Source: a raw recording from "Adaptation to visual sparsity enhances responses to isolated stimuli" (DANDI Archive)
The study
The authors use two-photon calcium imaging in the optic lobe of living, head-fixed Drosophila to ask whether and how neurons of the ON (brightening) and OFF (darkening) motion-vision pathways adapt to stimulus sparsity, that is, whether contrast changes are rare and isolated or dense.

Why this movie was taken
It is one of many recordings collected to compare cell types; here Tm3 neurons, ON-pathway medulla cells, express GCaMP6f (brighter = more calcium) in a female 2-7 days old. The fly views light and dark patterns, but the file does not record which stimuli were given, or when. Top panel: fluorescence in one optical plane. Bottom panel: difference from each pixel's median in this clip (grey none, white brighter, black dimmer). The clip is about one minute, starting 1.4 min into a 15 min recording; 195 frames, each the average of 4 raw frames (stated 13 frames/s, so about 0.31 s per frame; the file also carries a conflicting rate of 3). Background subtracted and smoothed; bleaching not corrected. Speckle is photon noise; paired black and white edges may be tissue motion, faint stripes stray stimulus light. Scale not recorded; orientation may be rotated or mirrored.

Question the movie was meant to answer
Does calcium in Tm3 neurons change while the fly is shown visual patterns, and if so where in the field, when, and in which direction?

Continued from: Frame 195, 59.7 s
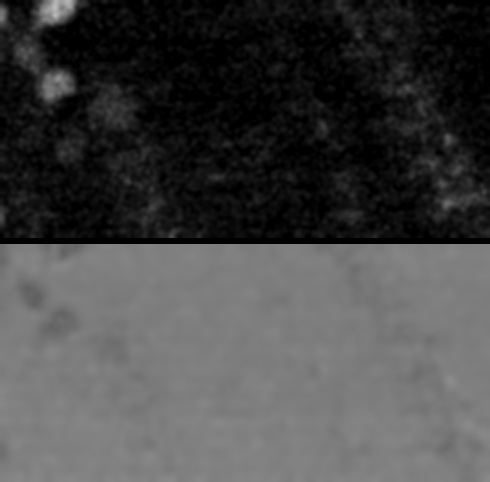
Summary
Tm3 neurons signal brightening: in other work, inhibition driven by L1 and GABA shapes their ON response (PMC6845231), and their probably cholinergic output helps drive T4 (PMC5435463). GCaMP6f reports the resulting calcium with a delay.

Three large transients crossed the arbor band and other arbor layers. The first was under way at 0.0 s, peaked at 0.6–0.9 s and had almost cleared by 1.8 s; arbors then lay at their lowest level until about 7 s. The second surged at the band's far end, away from the visible somata, from 8.3 s, reached the other columns by 9.2–9.5 s and cleared by 10.8 s. The third rose everywhere by 11.4 s and peaked together at 11.7 s. The best-defined soma generally rose later and cleared over seconds.

From 13.5 to about 23 s calcium stayed raised with repeated small surges, then declined to brief, weak rises, some along the whole band (28.6, 36.6 s), some mostly at the far end (32–34.2 s). Arbors dipped at 44–46 s and recovered abruptly at 46.2 s. After about 3–7 s they never fully returned to that low level.

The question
Yes, calcium in Tm3 changes: it rises along the arbor band, in parallel layers and connecting neurites, and later in some somata. The best evidence is 0.3–1.8, 8.3–10.8 and 11.4–12.6 s. The lowest arbor calcium, at 3–7 s, is probably the level in the dark; it is not proven inhibition.

The stimulus is not recorded, but stray screen light, judged from photon noise in unlabelled tissue, gives its overall brightness. It rose and fell with the first two transients, was lowest at about 4–6 s, stepped up with the third and then stayed high. Another Tm3 recording of the set shows arbor transients with each of six flashes of stray light. Brightening therefore probably drove the large rises. Local patterns remain unknown, so later small changes cannot be assigned to brightening or darkening, nor sparse stimulation separated from adaptation. Focus and tissue movement affect the weakest ones; bleaching appears minor, since the best-defined soma's lowest levels at 7 and 56 s match.

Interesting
1. Column order differed between transients. The far end lagged by about 0.6 s in the first, led by about 0.7 s in the second, and rose within about 0.1 s of the rest in the third. Fixed differences in column speed would not explain this. Light ramped up in the first two and jumped in the third, so bright edges crossing in different directions, then a sudden broad brightening, would fit. Moderately sure, because the first onset was missed and the second came in two steps. Test with faster imaging, mapped receptive fields and edges moving in opposite directions.

2. Arbor calcium fell while the screen stayed bright. After the step at 11.4 s the third transient cleared within about a second, and the later raised level shrank from 13.5 to about 40 s under steady light. Tm3 transience and slower adaptation could each contribute, as could weaker local contrast. Low to moderate confidence. Test with repeated identical flashes before, during and after dense and sparse patterns of equal mean brightness.

3. Somata outlast arbors and seem to integrate them. The best-defined soma stayed high at 3.4 and 10.8 s, climbed from 13.5 to 17.8 s while arbors did not grow, and stayed low when arbors recovered at 46.2 s. Moderately sure, since tissue moved slightly. Test by tracing single Tm3 cells and imaging soma and arbor together with a calcium-insensitive reference.

